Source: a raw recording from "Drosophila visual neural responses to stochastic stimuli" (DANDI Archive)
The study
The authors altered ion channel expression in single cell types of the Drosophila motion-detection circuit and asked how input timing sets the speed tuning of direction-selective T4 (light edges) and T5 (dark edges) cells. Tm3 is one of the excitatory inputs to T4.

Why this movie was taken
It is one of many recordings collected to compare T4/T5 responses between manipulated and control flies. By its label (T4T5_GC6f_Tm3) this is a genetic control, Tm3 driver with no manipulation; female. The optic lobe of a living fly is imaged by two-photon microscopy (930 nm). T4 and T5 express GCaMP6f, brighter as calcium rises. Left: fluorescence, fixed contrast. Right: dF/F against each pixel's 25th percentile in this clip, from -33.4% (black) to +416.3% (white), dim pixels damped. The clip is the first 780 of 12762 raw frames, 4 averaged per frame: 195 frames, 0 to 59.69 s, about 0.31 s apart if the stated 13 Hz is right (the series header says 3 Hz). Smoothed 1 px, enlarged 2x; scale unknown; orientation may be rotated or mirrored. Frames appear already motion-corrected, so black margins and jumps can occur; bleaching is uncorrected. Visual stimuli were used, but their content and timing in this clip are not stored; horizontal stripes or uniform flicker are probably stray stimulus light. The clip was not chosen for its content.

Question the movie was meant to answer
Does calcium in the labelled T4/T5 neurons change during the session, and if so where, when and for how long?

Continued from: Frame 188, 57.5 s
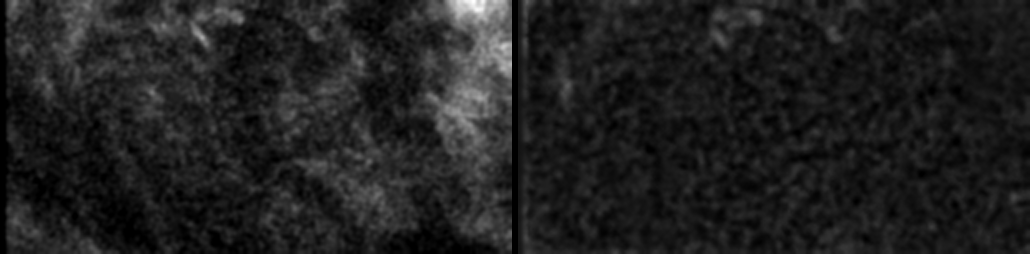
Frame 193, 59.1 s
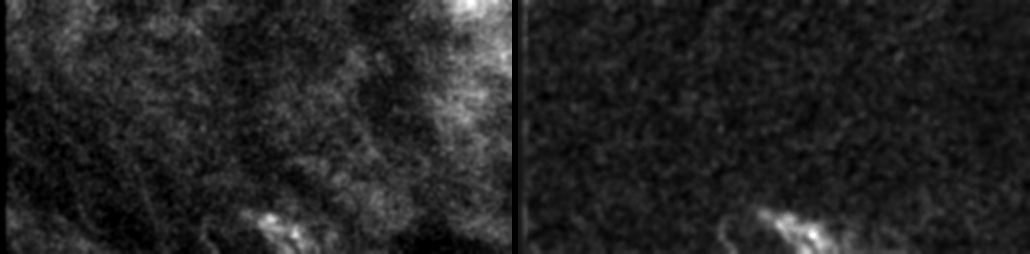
The labelled T4/T5 neurites at the lower border now respond strongly. The weak group at the upper border is nearly gone by 57.8 s, while the oblique fibres at the field edge stay slightly raised until 58.2 s. After a near-silent moment, a faint spot at the lower border at 58.8 s becomes a cluster of varicosities high in the dF/F range by 59.1 s, with a thin curved process beside it. Calcium entry into neighbouring cells could rise this fast.

The sequence repeats the first episode, frame for frame, 48 s later: the oblique fibres rise first, then the faint patch at the lower border, then the same varicosities. The stray light follows the same course as well, climbing to a low plateau before the cluster responds. Light and dark edges moving in each of two opposite directions, about 12 s apart, would make a 48 s cycle, and this looks like its light edge of the first direction beginning again. T4 cells are therefore the likely responders.

The resting neuropil keeps its place, so a recurring focus shift is not needed.

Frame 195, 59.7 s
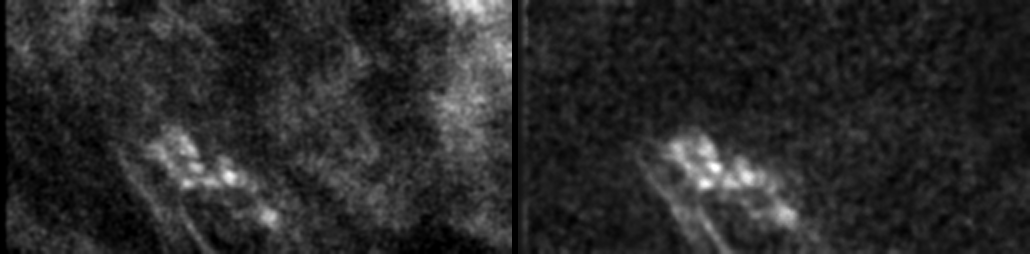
The labelled T4/T5 neurites are mid-response as the clip ends, with calcium passing from the lower-border group to neurites farther in. The largest varicosity reaches the top of the dF/F range at 59.4 s, then keeps about two fifths of its signal in the same place at 59.7 s. Swellings farther inward, only faint at 59.4 s, are then bright. An edge crossing neighbouring columns would do this, opening calcium channels ahead while the first cells clear their calcium.

The large swelling and the thin parallel processes beside the cluster closely match 11.4–11.7 s, exactly one 48 s cycle earlier. The same neurites therefore respond in the same order to what is probably the same light edge, and the surrounding neuropil has not shifted. Reproducible recruitment of fixed neurites is what a retinotopic map of direction-selective cells should give.

Across the minute, two rises and two falls in stray light accompanied four waves before this third rise brought the fifth. The first two ran inward from the lower border and the next two ran back along a neighbouring strip, which fits light and dark edges of two opposite directions. The stored clip does not contain the stimulus itself.

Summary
T4 and T5 detect moving light and dark edges by comparing differently delayed inputs from neighbouring points in visual space. Motion in the preferred direction depolarises them, voltage-gated channels admit calcium, and GCaMP6f brightens. In this control fly the labelled neurites were mostly at rest, interrupted by travelling waves of calcium. The first (10.8–13.8 s) and second (23.1–25.2 s) ran from the lower border inward to the upper. The third (33.2–35.4 s) and fourth (45.2–47.7 s) ran from the upper border to the lower. A fifth (from 58.8 s) repeated the first, neurite by neurite, 48 s later. A stray-light signal, equal in tissue and dark gaps, rose during the first, third and fifth waves and fell during the second and fourth. This suggests light edges driving T4, then dark edges driving T5, in one direction and then the opposite one. The resting neuropil shifted by only a fraction of a varicosity's width, so focus movement is not needed to explain the waves.

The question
Yes, calcium changes. Strong rises, up to several hundred percent, last about 0.3–0.9 s at any one place and fall to roughly half per 0.3 s frame, about as fast as GCaMP6f allows. They form waves of about 2–3 s, separated by quiet periods of about 7–10 s. The clearest frames are 11.1–13.2, 23.4–24.6, 33.5–35.1, 45.8–47.1 and 59.1–59.7 s, against rest at 0 s, 14.8–20 s and 42.5 s. They lie mainly in the neuropil opposite the brightest region, probably the lobula plate. The mid-field neuropil rises by about 20–35% at 23.7 and 47.1 s. The uniform 20% plateau at 15–20 and 38–44 s is stray light, not calcium. In two other control flies of this genotype, responses and stray light followed nearly the same timing, so both are locked to the stimulus. The stimulus record is missing, so edge polarity and direction are inferred, and T4, T5 and layers are not directly identified. The clip shows nothing about speed tuning or a manipulation.

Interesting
First, waves of opposite order use different strips. The first two share a path and the next two share another, displaced toward the mid-field by about a tenth of the field's width. Axons of T4/T5 cells with different preferred directions end in separate lobula plate layers (PMC5582866), so these are probably two adjacent layers, each receiving T4 and T5. I am confident of the two strips, moderately of the layers. Stimulus-aligned imaging with a layer marker would test this.

Second, the mid-field neuropil responds during falls in light and hardly during rises, while the brightest neuropil shows a weak rise of roughly 10–15% with light edges. The first may be T5 dendrites in the lobula and the second T4 dendrites in the medulla, where other work places them (PMC6361130). My confidence is moderate for the first and low for the second, since its high baseline hides change and small shifts coincide. T4- or T5-specific labelling would decide.

Third, thin processes brighten beside the varicosities and seem to change place between frames (12.0–12.6 s), with the same fibres returning at 59.7 s. They are probably neighbouring axons active in turn, carrying calcium signals outside their terminals. Sparse labelling with fast volumetric imaging would follow single axons.

